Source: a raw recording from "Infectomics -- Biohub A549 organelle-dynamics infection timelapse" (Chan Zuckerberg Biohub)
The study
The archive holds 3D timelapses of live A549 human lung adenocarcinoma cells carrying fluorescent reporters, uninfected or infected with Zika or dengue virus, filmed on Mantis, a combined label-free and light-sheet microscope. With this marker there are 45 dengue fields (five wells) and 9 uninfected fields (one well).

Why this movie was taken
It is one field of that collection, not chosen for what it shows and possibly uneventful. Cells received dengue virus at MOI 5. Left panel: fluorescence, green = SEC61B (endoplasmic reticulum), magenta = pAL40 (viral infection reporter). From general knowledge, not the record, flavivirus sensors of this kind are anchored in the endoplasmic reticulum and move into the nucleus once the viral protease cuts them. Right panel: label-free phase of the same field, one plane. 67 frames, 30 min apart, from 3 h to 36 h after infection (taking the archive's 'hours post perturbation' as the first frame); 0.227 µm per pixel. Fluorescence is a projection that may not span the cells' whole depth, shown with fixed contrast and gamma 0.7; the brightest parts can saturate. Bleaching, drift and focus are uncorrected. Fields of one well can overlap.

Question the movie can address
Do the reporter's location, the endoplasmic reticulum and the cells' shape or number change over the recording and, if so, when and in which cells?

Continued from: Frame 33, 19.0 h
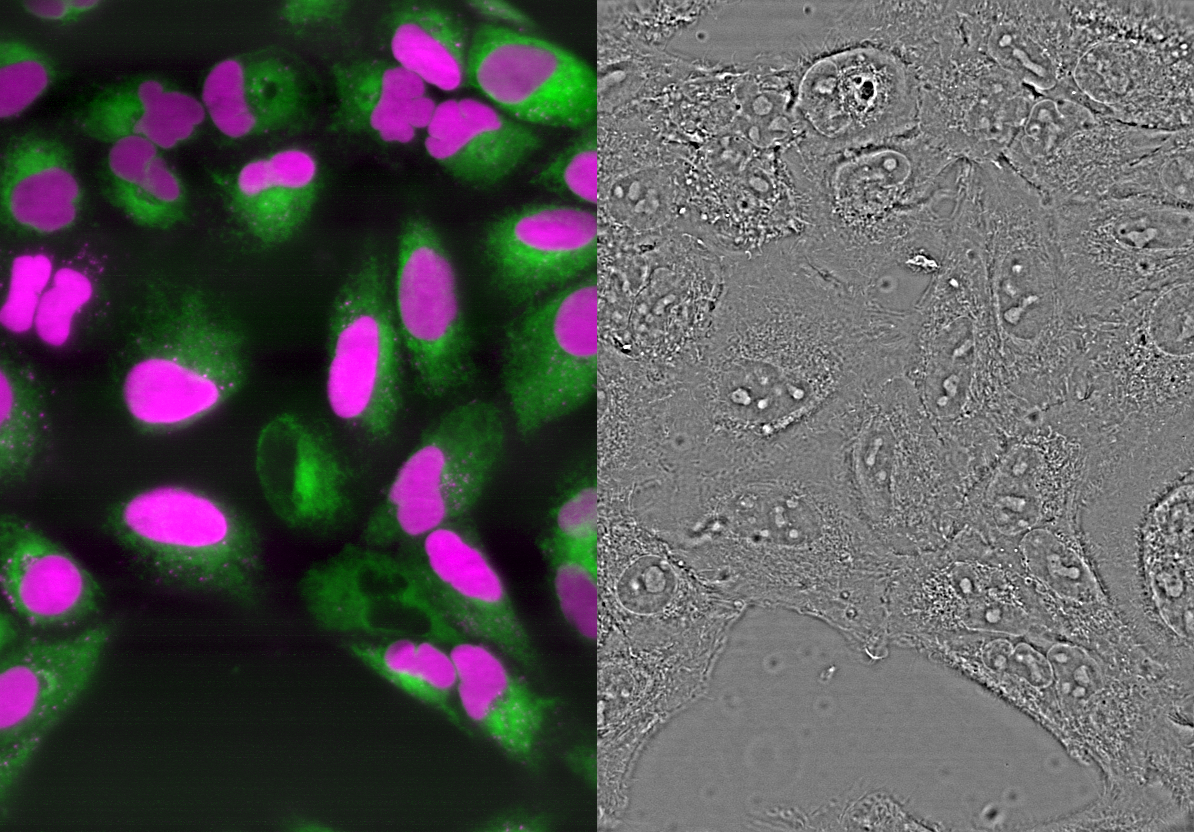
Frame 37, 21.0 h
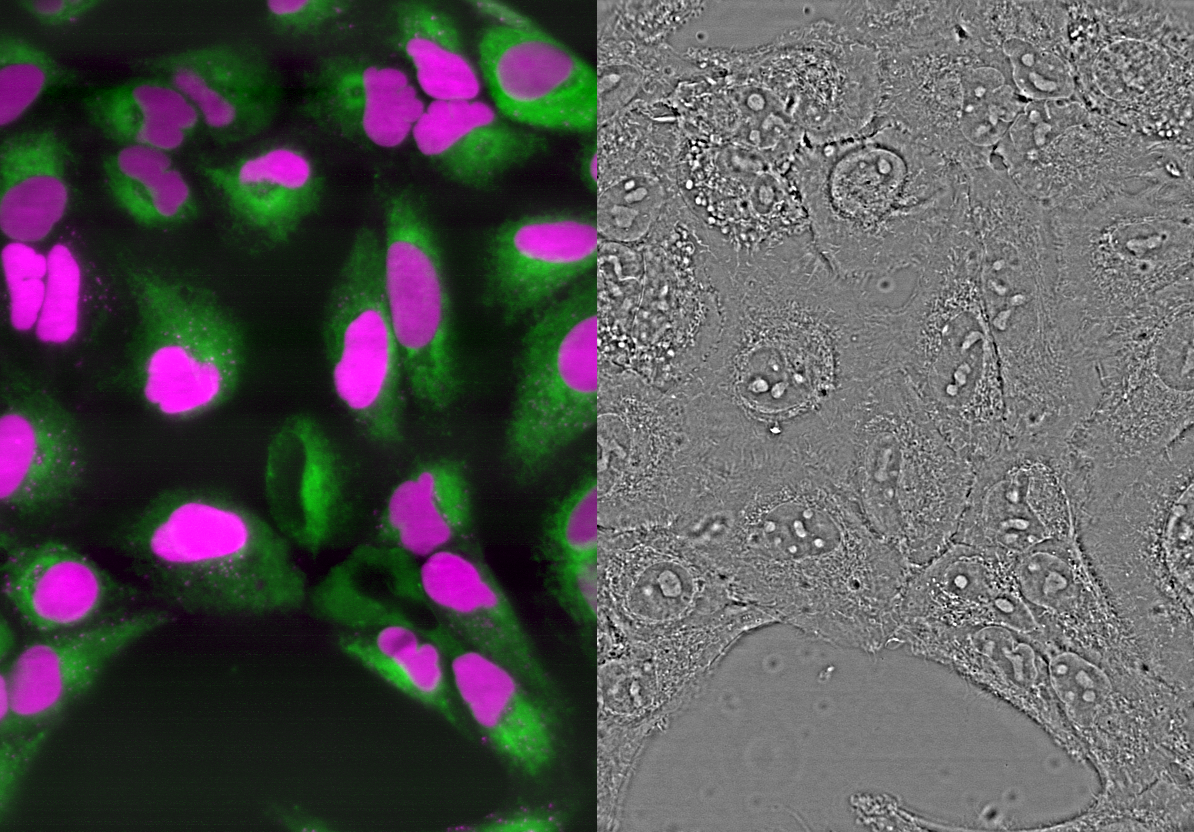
Nuclear deformation is spreading among reporter-filled cells without new division. The upper daughter of the large central cell has a smooth, teardrop-shaped nucleus at 19 h; it is notched by 20 h, then compact and indented by 21 h, with ER and reporter puncta gathering at the indentation. Its sister's nucleus becomes mildly irregular from 20.5 h. Perinuclear ER crowding or cytoskeletal force could do this; dengue remodelling is possible but not shown. The SEC61B-rich daughter also keeps a tighter ER ridge against its dark nucleus, so this arrangement does not depend on detectable reporter release.

One lobed nucleus in the upper trio briefly dims at 20 h while faint reporter haze surrounds it, then refills by 20.5 h without the cell rounding. A transient nuclear-envelope leak could explain this, but one frame is weak evidence.

The rounded upper-left cell flattens by 21 h, so its retraction was reversible rather than death. Its neighbour below rounds instead, with its nucleus still intact.

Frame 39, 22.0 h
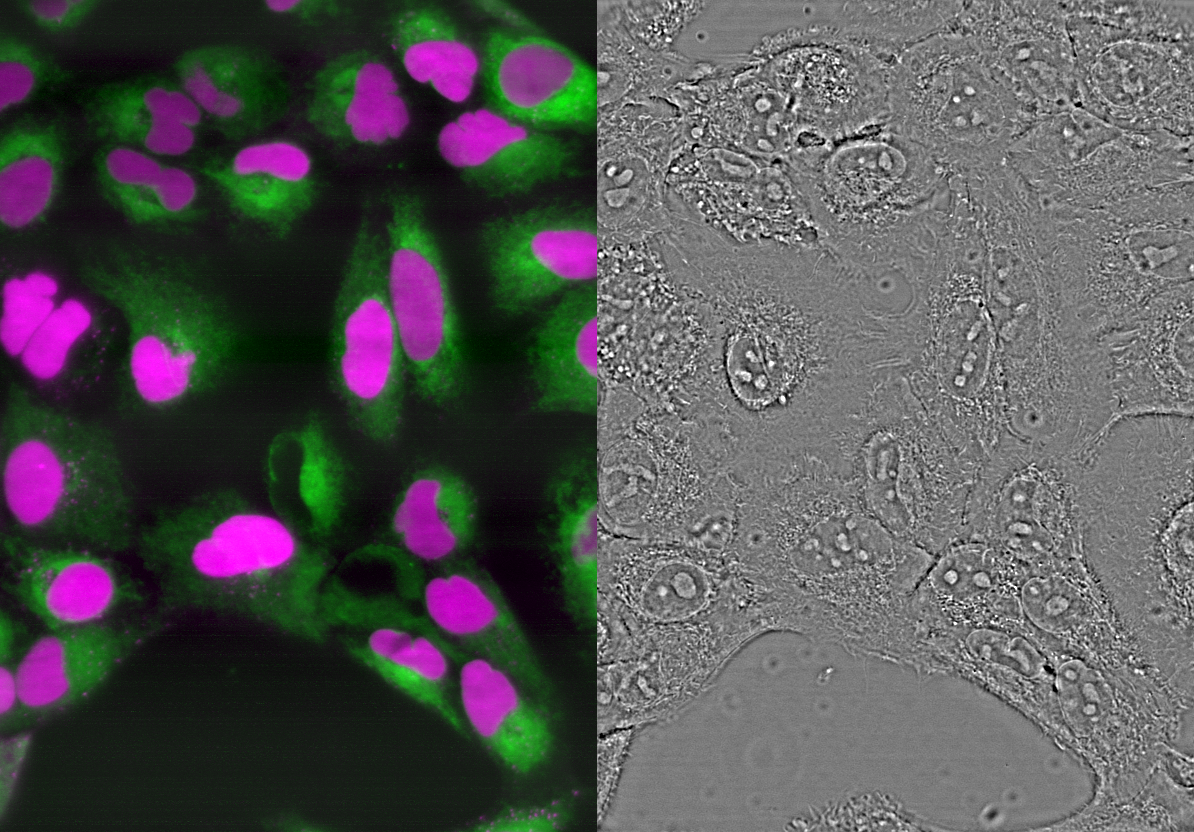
The deformation of reporter-filled nuclei deepens without division, and the ER keeps occupying the hollows. The upper daughter of the large central cell pulls its nucleus into a compact body with a small projection facing the SEC61B and puncta cluster, while its sister's nucleus goes from mildly irregular to clearly lobed. The late-filling cell between the trio sisters and one of the upper-left pair also have curved nuclei with SEC61B in the concavity. Pulling or pressure from the perinuclear ER and its cytoskeleton, around the centrosome for instance, fits this pattern. Flaviviruses, dengue included, do gather ER into perinuclear replication compartments (PMC10754076), but indented nuclei with SEC61B in the hollow also occur in uninfected cells here, and nearby smooth oval nuclei are just as full of reporter, so neither infection nor reporter accumulation is enough to explain the deformation.

At the right margin a spread cell withdraws its lower cytoplasm by 22 h, opening bare substrate, and the upper-right trio moves apart, so cells remain motile. The rounded cell below the upper-left pair partly flattens without dividing. The SEC61B-rich daughters' nuclei stay dark, one beside its persistent ER ridge. No division or death is clear.

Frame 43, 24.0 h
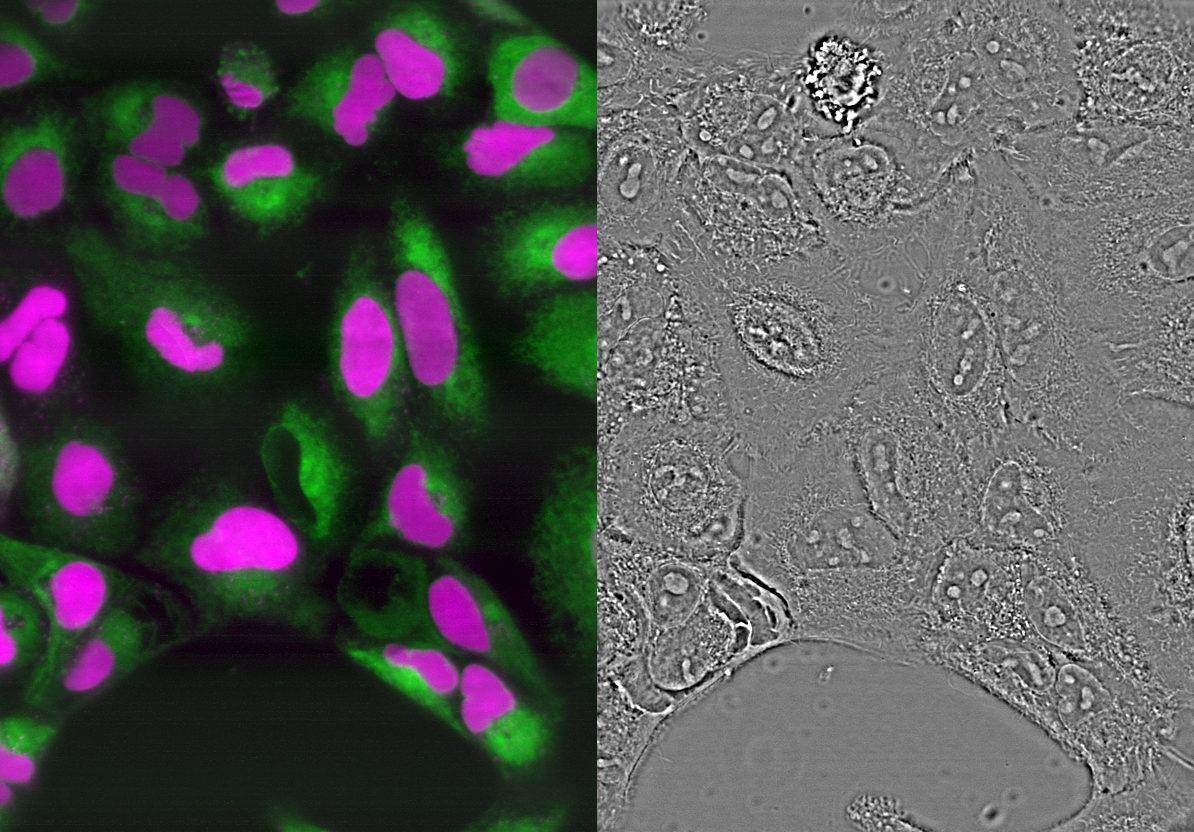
The first probable cell death has begun. The small-nucleus cell of the upper-left group, the one that had rounded around an inclusion and then respread, is flat at 23.5 h; by 24 h it has collapsed into a compact, blebbed sphere with strong phase contrast. Its reporter remains in a small clump (the stripes are probably movement during scanning) rather than filling the cell as in earlier mitoses. That favours apoptosis, but rounding and blebbing also occur in mitosis and one frame cannot settle it. Virus-induced stress is a candidate cause: no such collapse is seen in two uninfected fields, although these come from a single well.

The upper daughter of the large central cell continues deforming: its notched nucleus narrows into a crescent, mainly from 23 h, wrapped around a compact SEC61B spot with nearby puncta. This strengthens the case for local perinuclear force or crowding, though viral remodelling remains possible.

At the lower left, cells bordering the gap develop sharply outlined, SEC61B-poor spaces from 22.5–23 h, perhaps vacuoles or openings between retracting cells. The SEC61B-rich daughters' nuclei stay dark.

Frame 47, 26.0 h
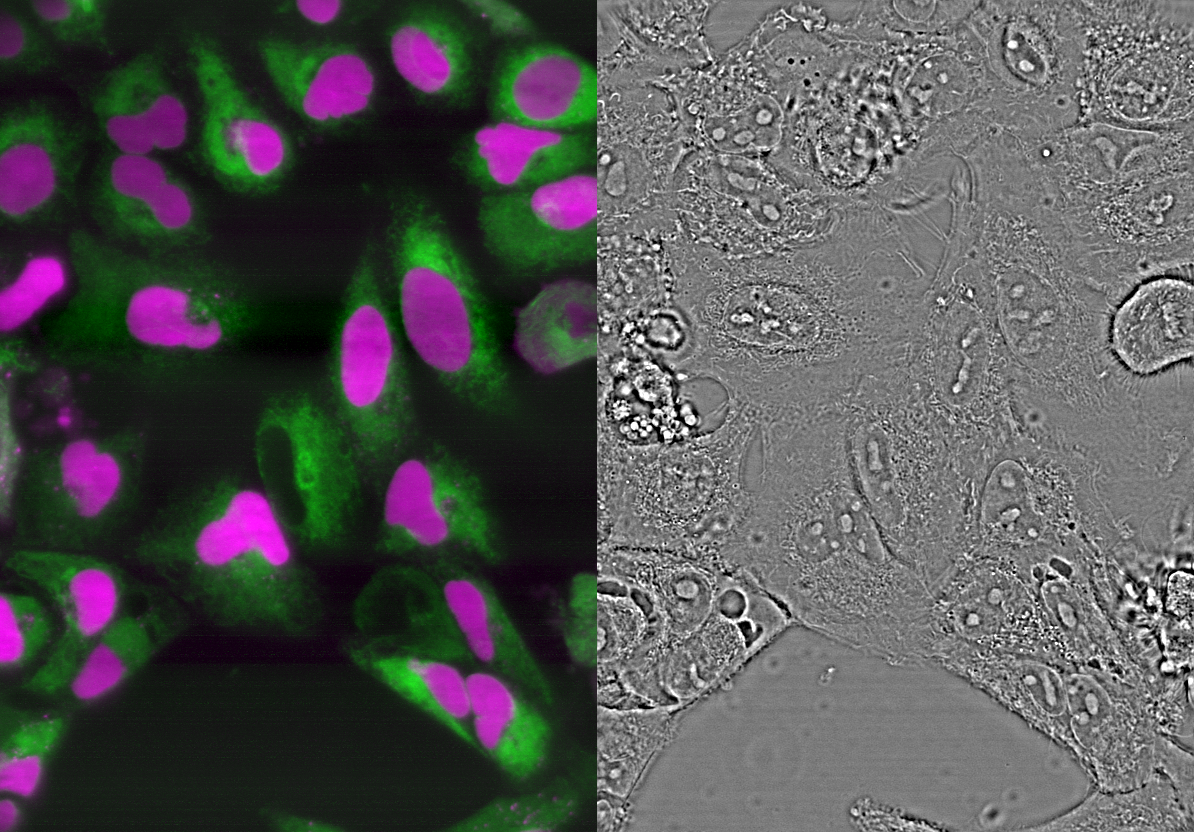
Cell death is now clear and is no longer confined to one cell. The collapsed upper-left cell loses nearly all its reporter and SEC61B by 25 h, leaving granular remains and settling the earlier doubt in favour of death. Its neighbour rounds at 24.5 h, then sends ER-rich cytoplasm upward alongside the debris, perhaps engulfing it.

The lower of the left-edge sisters follows. Its full nucleus tapers and sheds a fragment at 25.5 h, and by 26 h only faint reporter clumps remain amid large phase blebs. This suggests apoptosis followed by membrane rupture. Its similarly bright sister still holds its nucleus, so reporter load alone does not set the timing. Viral toxicity is the likely background, since uninfected fields show no comparable deaths, but the route to death in these cells is not reported.

At the right edge, one cell rounds with reporter dispersed, possibly in mitosis; another below it becomes strongly blebbed, its fate unclear.

The crescent nucleus of the large central cell's upper daughter broadens again around its ER-and-puncta hollow, so this deformation is partly reversible. The large nucleus above the gap instead folds into a V.

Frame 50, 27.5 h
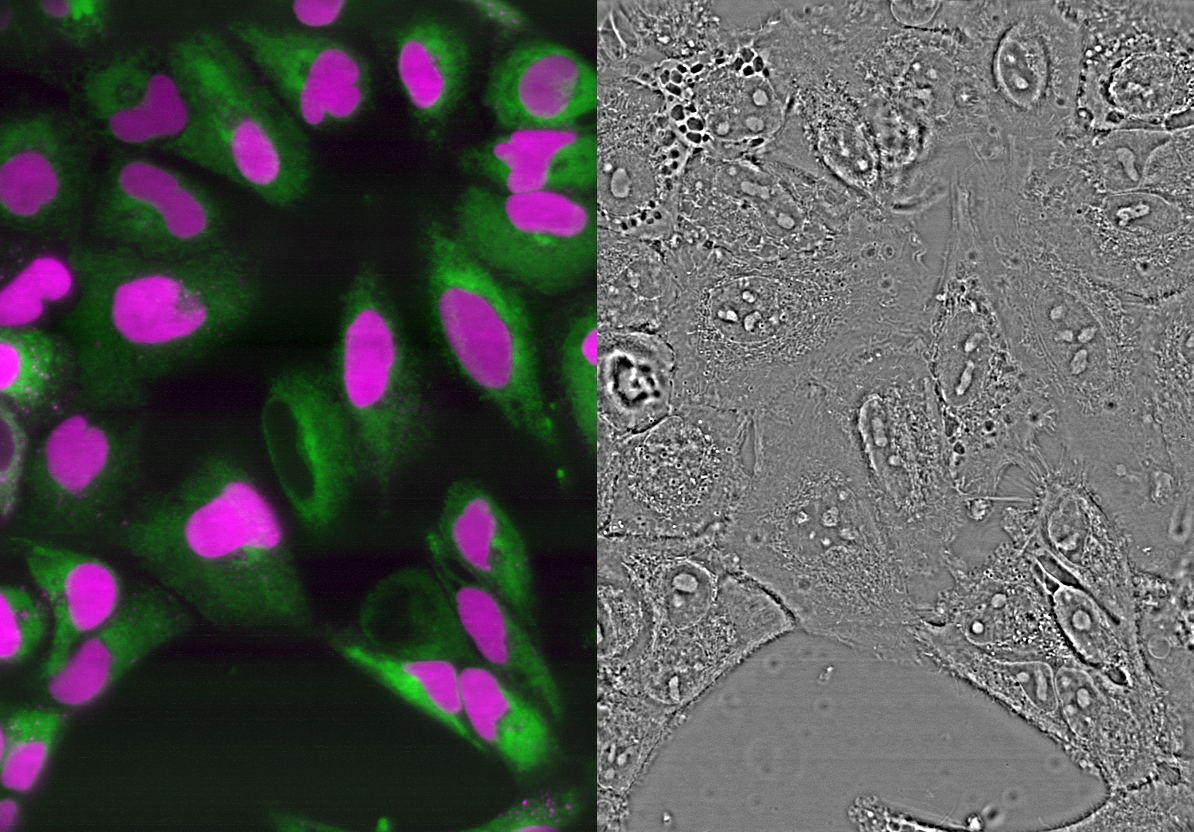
Some cells are still completing division and restoring their shape while others die. The rounded right-edge cell flattens by 26.5 h with bright reporter back in its nucleus, which supports mitosis and another disperse-and-refill cycle, although a second daughter is not visible. The blebbed cell below it loses its SEC61B signal and most of its blebs are gone from view by 27.5 h, consistent with death or detachment. At the left edge, the dead sister's remains shrink as an ER-rich cell moves in, perhaps engulfing them.

Nuclear deformation again proves reversible: the V-shaped nucleus unfolds by 27 h and the former crescent is nearly oval, its ER-and-puncta hollow now shallow. This fits changing local force better than fixed structural damage.

The SEC61B-poor spaces at the lower left close by 27 h, while a honeycomb of similar spaces opens around an upper-left cell. They could be vacuoles or gaps in retracting cell margins. The late-filling cell that lay between the trio sisters retracts toward the lower-right cluster, leaving fine fibres.

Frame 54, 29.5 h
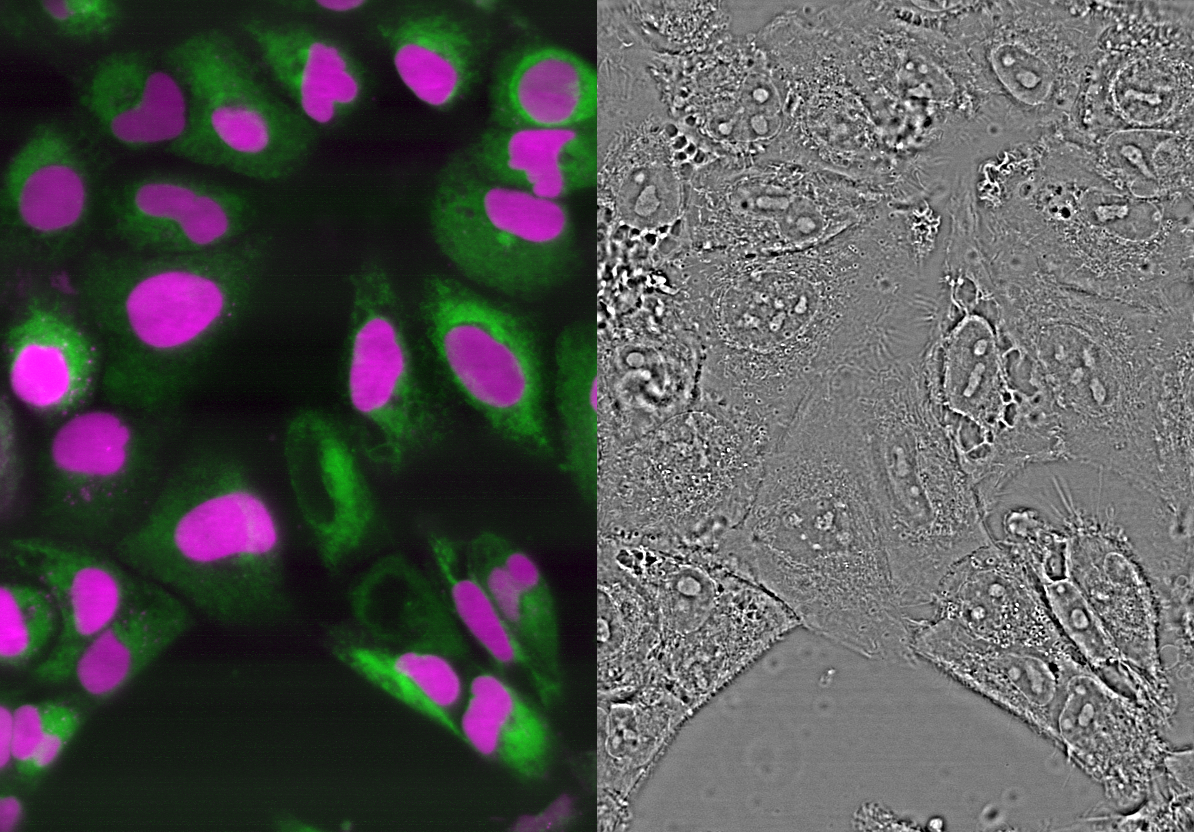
Death now reaches the second left-edge sister. Its two-lobed nucleus stays full of reporter through 28.5 h, but by 29 h only faint clumps remain amid large phase blebs, so its contents were lost within one frame interval. It dies about three hours after its sister, consistent with a shared history or similar viral load, though neither is proven. The adjacent ER-rich cell shifts into fuller view with a compact, intensely filled nucleus.

In the upper daughter of the large central cell, the ER-and-puncta hollow fills in until the nucleus is a smooth oval, so even its crescent stage left no lasting deformation. The upper cell of the lower-right cluster goes the other way: as it pulls back and bares substrate, its nucleus separates into a bright round lobe and a dimmer part by 29 h. Constriction or early fragmentation could explain this.

The honeycomb at the upper left largely closes while similar spaces enlarge around the cell above the SEC61B-rich daughter, whose ER thins into coarse peripheral strands. These spaces fit margin retraction, but vacuoles remain possible.

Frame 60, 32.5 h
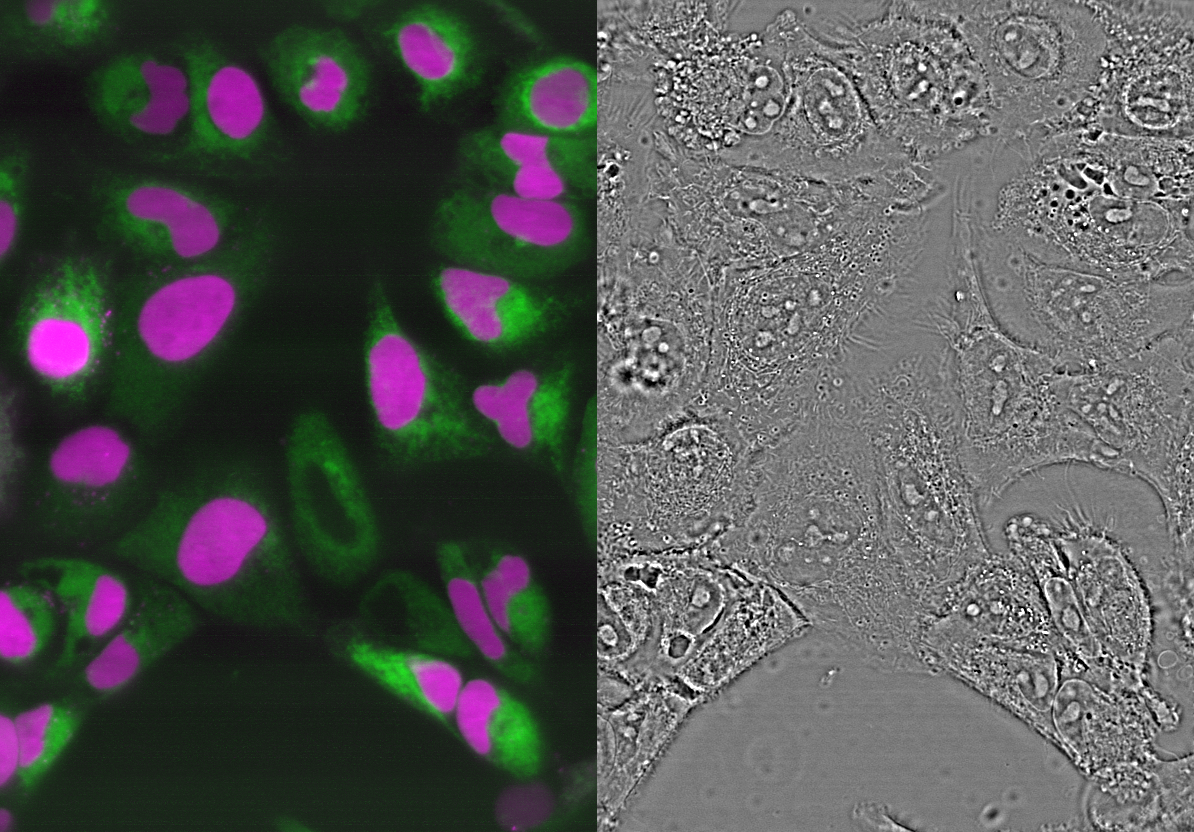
Late in the recording, a cell with a large nuclear reporter pool can still complete mitosis even as others nearby have died. The broad cell below the upper-right group keeps a full nucleus until 30.5 h. By 31 h its reporter has dispersed and the cell is retracting; it is round with fine fibres at 31.5 h, then by 32 h two daughters have refilled their nuclei. Both nuclei are misshapen, one three-lobed, with SEC61B heaped on one side, so ER crowding or uneven nuclear reassembly at mitotic exit could create some deformations.

The two-part nucleus in the lower-right cluster persists and its dim part brightens, favouring constriction over early fragmentation. The cell above the SEC61B-rich daughter respreads and closes its spaces, supporting reversible margin retraction. In the upper-right group, however, rounded SEC61B-poor holes, already small and few at 29.5 h, enlarge and multiply beside the nucleus through 32 h; lying inside the cytoplasm, they look more like vacuoles. The SEC61B-rich daughter's ER ridge relaxes toward an even ring around its still-dark nucleus, so that polarity was not fixed remodelling.

